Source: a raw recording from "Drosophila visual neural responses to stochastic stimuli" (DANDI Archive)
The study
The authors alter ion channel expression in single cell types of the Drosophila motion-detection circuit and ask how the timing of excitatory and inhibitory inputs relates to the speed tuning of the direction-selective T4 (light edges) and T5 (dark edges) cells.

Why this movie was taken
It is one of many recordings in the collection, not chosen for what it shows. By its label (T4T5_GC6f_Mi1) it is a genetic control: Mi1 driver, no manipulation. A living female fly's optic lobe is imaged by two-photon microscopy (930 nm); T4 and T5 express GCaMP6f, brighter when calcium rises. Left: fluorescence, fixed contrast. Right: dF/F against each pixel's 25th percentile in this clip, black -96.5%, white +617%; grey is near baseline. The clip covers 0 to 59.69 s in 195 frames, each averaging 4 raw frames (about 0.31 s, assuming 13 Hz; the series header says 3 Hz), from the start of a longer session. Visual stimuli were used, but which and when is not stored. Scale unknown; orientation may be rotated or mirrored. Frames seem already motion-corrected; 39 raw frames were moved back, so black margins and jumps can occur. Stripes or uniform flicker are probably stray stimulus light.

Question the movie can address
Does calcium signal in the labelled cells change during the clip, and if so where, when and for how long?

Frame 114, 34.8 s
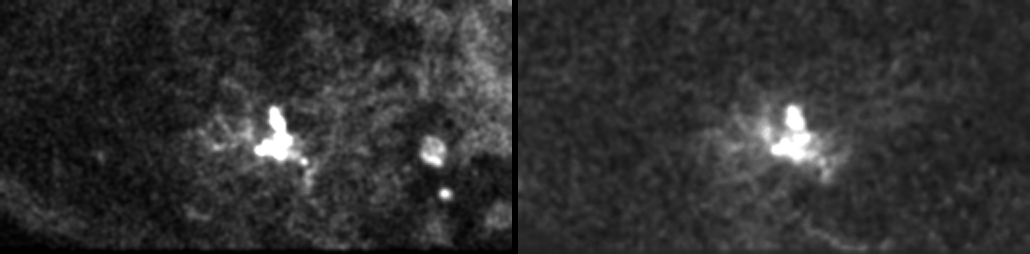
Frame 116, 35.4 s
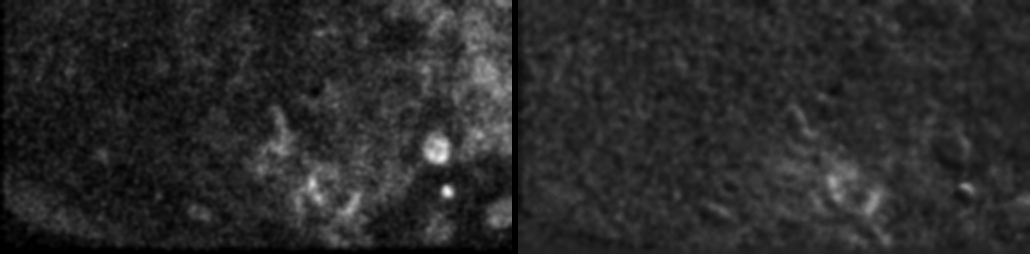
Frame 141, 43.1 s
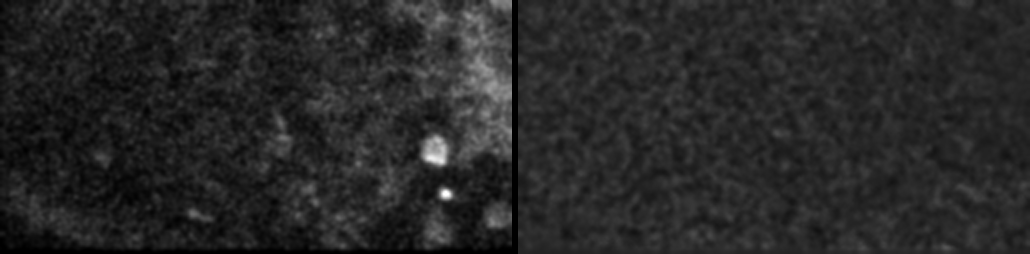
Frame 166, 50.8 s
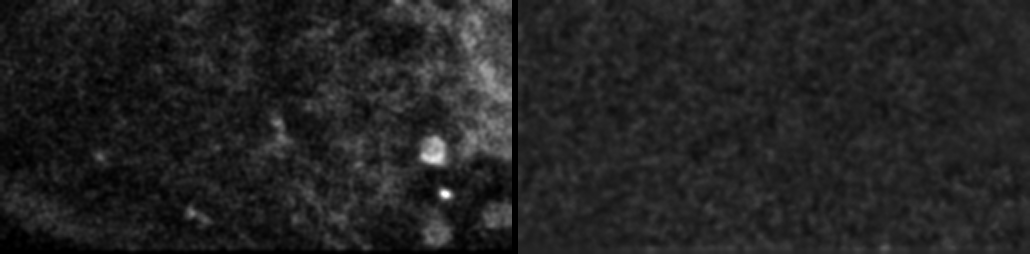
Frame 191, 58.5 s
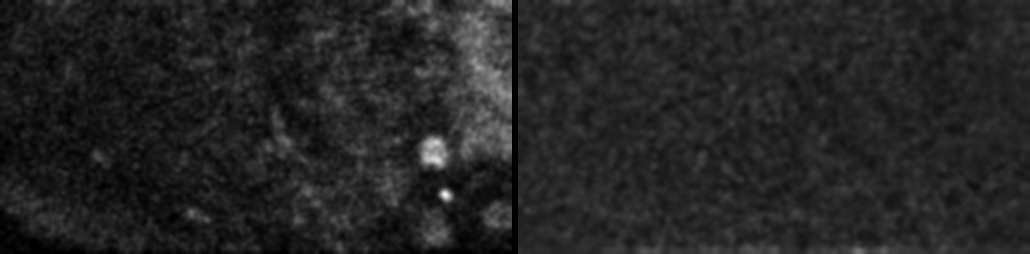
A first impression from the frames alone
What look like the same compartments respond in bouts travelling in opposite directions, with unequal strength. Seen in the close-ups: the two adjoining compartments lit at 59.1 s (inward bout) lie at nearly the same place, with the same spacing, as the two lit at 35.7 s (outward bout), but are saturated at 59.1 s and only moderate at 35.7 s. The pair of beads beside the main cluster at 11.7 s (inward) also closely matches the bead pair at 34.8 s (outward). The notes say the paths overlap but not that individual compartments are shared. Established: T4/T5 subtypes prefer one direction and respond little to the opposite one. Inference: this could be one set of terminals with a weak null-direction response, cells tuned to an intermediate axis, or oppositely tuned boutons unresolved at this scale. The first two would give a direction index at a single site, which is what the study's manipulations should alter.

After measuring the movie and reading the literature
One nerve-ending cluster answers opposite motion, unequally
In one fly, one small cluster of motion-sensing nerve endings lit up strongly in two inward sweeps of activity and about a third as strongly in the single strong outward sweep, which fits the incomplete direction preference already published for these cells.

The tests that would settle the biology could not be run: stimulus direction and polarity are not stored, only one motion axis is identifiable, and there is one strong outward sweep. One test also went against a general claim: starting from outward-preferring peaks in this movie, none of 7 patches matched the inward sweep.

T4 and T5 neurons report the direction of visual motion, and their terminals are sorted into layers by preferred direction. In this control fly, calcium activity crosses the tissue in five brief bouts, inward from the margin in bouts 1, 2 and 5 and outward in 3 and 4. Bouts occur at similar times in other flies, so a shared stimulus is the likely cause (inference).

The reader proposed that some compartments respond in both directions. For one margin cluster this holds. After registration on static bodies its shape in the outward sweep (frame 117) matches the inward sweep (frame 193) with r=0.91 at zero shift; two inward sweeps match at 0.94. The offset is about half a pixel. The match survives lighter smoothing (0.89) and removal of baseline anatomy (0.86). Quiet frames reach 0.37 at most, and bout 2 lights a different structure in the same box, 11 pixels away. Strength is unequal: dF/F 3.2-3.6 inward, partly clipped, and 1.3 outward. The bead group prefers outward, with a less exact match (0.57-0.79).

Preference maps show adjoining bands of opposite preference, which I infer to be neighbouring layers. Weak null responses or an oblique preferred axis explain the margin best, together about 70%. Mixed, unresolved boutons remain possible, about 20%, and the outward pattern's residual is larger than quiet spread. Averaging four raw frames cannot join bouts 22 s apart; clipping biases the strength ratio but does not create the overlap, since the outward response is unclipped.

Other flies disagree. A CT1 control shows none of 13 patches; a Slo control 0 or 2 of 4 depending on which frames count as quiet; two Mi1 controls show matches, many in probable dendrite bands, and 4 of 7 and 1 of 5 elsewhere.

The outward response at the margin is longer, 1.1 against 0.6 s, but not consistently so elsewhere.

The nearest paper opened, PMC5582866, gives average selectivity of about 0.8 per pixel, which already implies residual opposite responses; T5 recordings show a null-direction depolarisation, and diagonal tuning is published. The source paper could not be opened. The observation is sound at one site; the biology is ordinary.

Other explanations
1. Oppositely tuned boutons intermingled below resolution: about 20% at the margin, more at the beads. For: an oppositely tuned band adjoins, a different active structure lies 11 px away, bead matches are inexact (0.57-0.79), and the margin residual exceeds quiet spread. Against: two sets would need one shape within 0.5 px. 
2. Non-directional response (flicker, or a process common to both): about 5%. For: outward response is slower. Against: it follows the sweep's position. 
3. Scattered or out-of-focus light: about 3%. At frame 117 the cluster is itself among the brightest active sites, with sharp structure. 
4. Residual motion, anatomy or display: about 2% for the overlap. Quiet frames max 0.37; partial correlation 0.86 after removing anatomy. Clipping does affect the strength ratio: 0.36-0.41 is an upper bound.

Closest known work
NEAREST: PMC5582866 (opened): T4/T5 calcium in all four lobula plate layers; per-pixel (PD-ND)/(PD+ND) averages about 0.8 for gratings and for ON and OFF edges. Same: index and tissue; an average of 0.8 already implies a residual opposite response. Differs: our single, clipped site is lower (0.45), and the overlap is shown by shape. Nothing of substance is left as new.
PMC6917495 (opened): whole-cell T5; null response is a dip followed by a depolarising peak. Differs: voltage, not terminal calcium.
PMC8769539 (opened): six T4/T5 subtypes with diagonal tuning; supports the oblique-axis reading.
PMC5047565 (opened): regions shared between diagonal and cardinal motion; region-level only.
PMC4978522 (abstract in search only): preferred enhancement and null suppression in T4.

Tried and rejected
Phase correlation with a normalization option failed; replaced by template matching. Frames 40-46 and 50 (raw frames moved back, black margins) were not relied on, so the process peak at frame 40 is discounted. The low 'process (f114)' amplitude in bout 5 was not read as failure to repeat, because the clip ends there. Whole-band ratio of maxima (median 0.48) not used: maxima are biased upward, and local pattern correlation between bouts 5 and 3 varied from 0.09 to 0.81. Wide bead box (39 v 115 r=0.72) replaced by a narrow one. Longer opposite response as a general feature: rejected. My first count for the Slo fly (0 of 4) proved sensitive to the choice of quiet frames (2 of 4).

